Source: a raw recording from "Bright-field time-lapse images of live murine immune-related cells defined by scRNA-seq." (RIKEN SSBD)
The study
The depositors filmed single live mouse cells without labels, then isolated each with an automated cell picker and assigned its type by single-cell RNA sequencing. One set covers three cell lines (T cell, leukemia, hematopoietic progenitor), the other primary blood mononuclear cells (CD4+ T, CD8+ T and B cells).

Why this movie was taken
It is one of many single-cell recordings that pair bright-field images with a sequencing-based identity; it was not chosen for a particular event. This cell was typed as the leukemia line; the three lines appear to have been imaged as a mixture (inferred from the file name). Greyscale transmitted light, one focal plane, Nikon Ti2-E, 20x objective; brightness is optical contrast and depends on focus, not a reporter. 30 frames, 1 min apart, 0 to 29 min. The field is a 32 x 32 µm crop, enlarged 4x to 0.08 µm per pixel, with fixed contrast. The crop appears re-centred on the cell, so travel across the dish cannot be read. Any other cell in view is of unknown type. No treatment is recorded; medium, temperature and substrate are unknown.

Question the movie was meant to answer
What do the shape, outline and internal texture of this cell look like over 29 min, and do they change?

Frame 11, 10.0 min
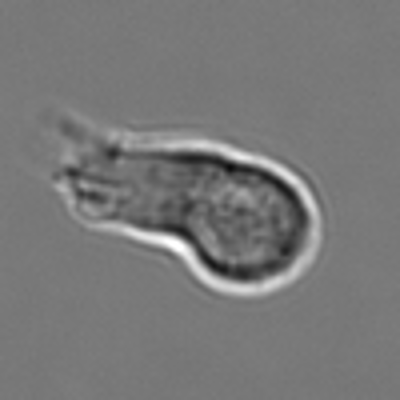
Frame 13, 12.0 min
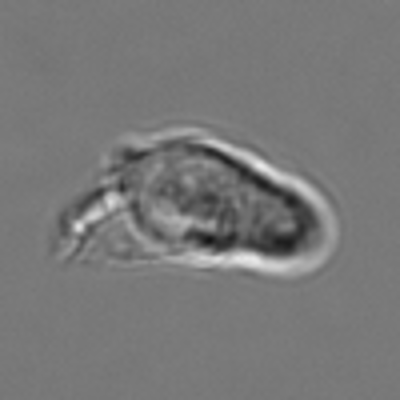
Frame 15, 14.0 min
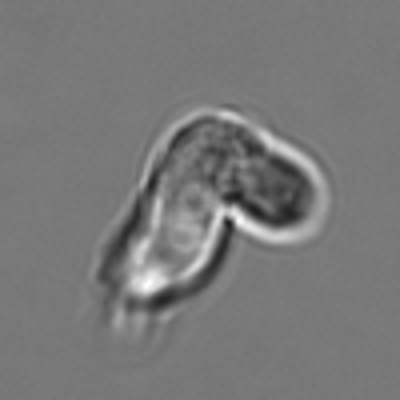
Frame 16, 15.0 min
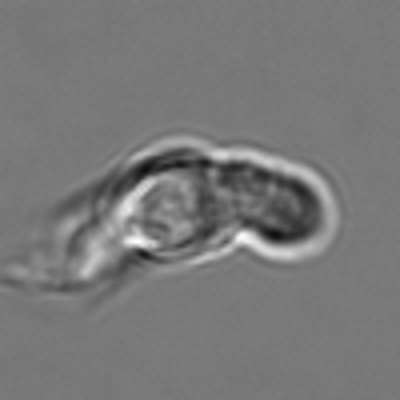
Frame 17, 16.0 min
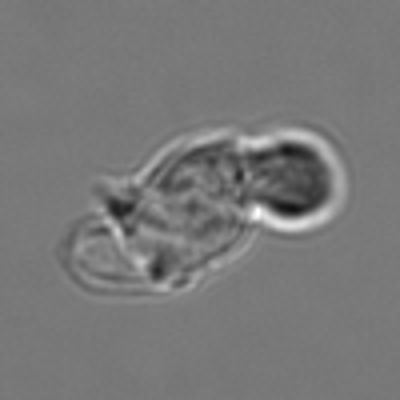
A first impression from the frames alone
The cell's long axis sweeps roughly half a turn, mostly in one rotational sense, through the compact phase. The notes treat each swing of the axis as separate pivoting or steering. Taken in order, the folded end points roughly left at 10-12 min, lower left at 13-16 min, steeply down at 18 min, straight down at 22 min, then lower right or right by 26-29 min. By eye this is about 160 degrees counterclockwise over 19 min, with partial reversals at 15, 25 and 28 min. The axis at 19-21 min is ambiguous. If real, the compact phase was not a polarity reset: one axis was kept and turned. Three readings are possible: a persistent turning bias in the protrusive end (left-right bias is reported in other leukocyte-like cells), a cell pivoting on a point attachment, or passive drift.

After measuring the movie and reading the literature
Cell's axis turns half around, by wandering
One mouse leukemia cell ends up pointing about 160 degrees from where it pointed 19 minutes earlier, but it swings back and forth on the way and loses a readable axis for about three minutes, so the film does not show a steady one-way turn.

The tests that would settle this cannot be run: no fast or three-dimensional imaging, no uncropped field, and only two elongated cells. The test that could be run, for a preferred sense of turning, was not significant.

This leukemia cell has a smooth dark knob at one end and thin folds at the other. The reader proposed that this axis turned about 160 degrees counterclockwise between 10 and 29 min, mostly in one sense, and was kept through the compact phase.

The endpoints hold up in this one cell. The fold end pointed left at 10 min and lower right at 29 min by outline axis and by hand-placed landmarks, a net 161-164 degrees.

A one-way sweep is not established. Leaving out 19-21 min, 9 of 13 or 10 of 14 larger steps are counterclockwise, depending on the measure. Randomly flipping signs gives so large a net in 7-14% of trials, 12-29% with true one-minute steps only, and 15-51% with the compact frames included. The test would find a drift of this size only 37% of the time, so a modest bias is not excluded.

The compact phase is ambiguous, and my measurements conflict. The hand-placed fold tip jumps by more than 130 degrees twice, while the automatic outline axis passes through fairly smoothly on an almost round outline. The knob lies over the body, 1.2 um from its centre at 20 min. Fold tips blur while the knob stays sharp, so tipping toward end-on is likely. But folds blur similarly at 14 min, and the outline is just as short at 17, 22 and 24 min. Projection of a tipped cell could therefore produce part of the apparent in-plane turn, and recentring hides any pivot.

Before this window the folds already pointed lower right at 0-1 min; the cell rounded at 5-8 min and repolarized to the upper left. So the chosen window starts just after a reset, and the cell ends as it began.

Of five other movies, one has a usable axis. It nets +125 degrees, 8 of 14 larger steps counterclockwise, p=0.09, with a rounded interval, while its granule moves the other way. Two cells sharing a sense is expected half the time. The other four are mostly round.

The record is silent and no paper was found. The nearest paper opened, PMC10553818, shows stimulated neutrophil-like cells turning continuously while polarized; PMC3110194 shows crawling microglia turning both ways. What remains new is only a description of one unstimulated cell. Irregular reorientation, probably with an end-on phase, is the best account; its cause is untested.

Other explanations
1. Intrinsic turning bias of the protrusive end: 0.08. For: same net sense in 2 of 2 elongated cells (two-sided chance 0.5). Against: not significant in either; reversals. 
2. Pivoting on a point attachment: 0.3, as a mechanical basis compatible with the best explanation. For: knob stays sharp while folds blur at 19-21 min. Against: recentring hides any fixed point, so untested.
3. Passive rotation by fluid: 0.1. Against: neck bending at 13-16 min, reversals. Not excluded, as no neighbour is in view.
4. Polarity lost and re-formed at 19-21 min: 0.3. For: hand-placed tip jumps of -147 and +131; this cell did round up and repolarize at 5-10 min. Against: a knob-like disc is visible at 20-21 min; the automatic axis is smooth.
5. Splice or frame artefact: below 0.02. Projection is a real concern and belongs to the best explanation.

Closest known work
Nearest: PMC10553818 (opened, excerpts): HL-60 neutrophil-like cells given local optogenetic stimuli generally turn continuously instead of depolarizing and repolarizing. Same: reorientation of a polarized leukocyte-like cell. Differs: stimulated, human line, TIRF. 
PMC3110194 (opened, excerpts): crawling microglia favour alternating turns. Same: spontaneous turning both ways. Differs: path, not body axis. 
PMC7010256 (opened, excerpts): chronic lymphocytic leukemia cells spontaneously polarize, filmed live. Differs: no axis rotation in excerpts. 
PMC12148041 (opened, excerpts): random-walk swimming by cell deformation in fly fat body cells; cites swimming leukocytes. 
PMC6527183 (abstract only): left-right bias in micropatterned endothelial cells. 
A leftward bias in neutrophil-like cells was not found; it is a recalled lead only. Left as new: only a description of this one unstimulated cell.

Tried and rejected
Interior texture correlation for rigid rotation: control recovers 30 degrees, real pairs correlate only 0.16-0.52, no result. Automatic end choice at 19-21 min: not trusted, but reported because it contradicts the hand-placed jumps. Outline length as a test of tipping: not specific. Drift reference: no neighbour in view. Pooling two cells for sense: rejected, post hoc. Cannot be run here: fast or three-dimensional imaging, uncropped field, bias across many leukemia cells (movie limit reached). A last literature query was refused for quota.

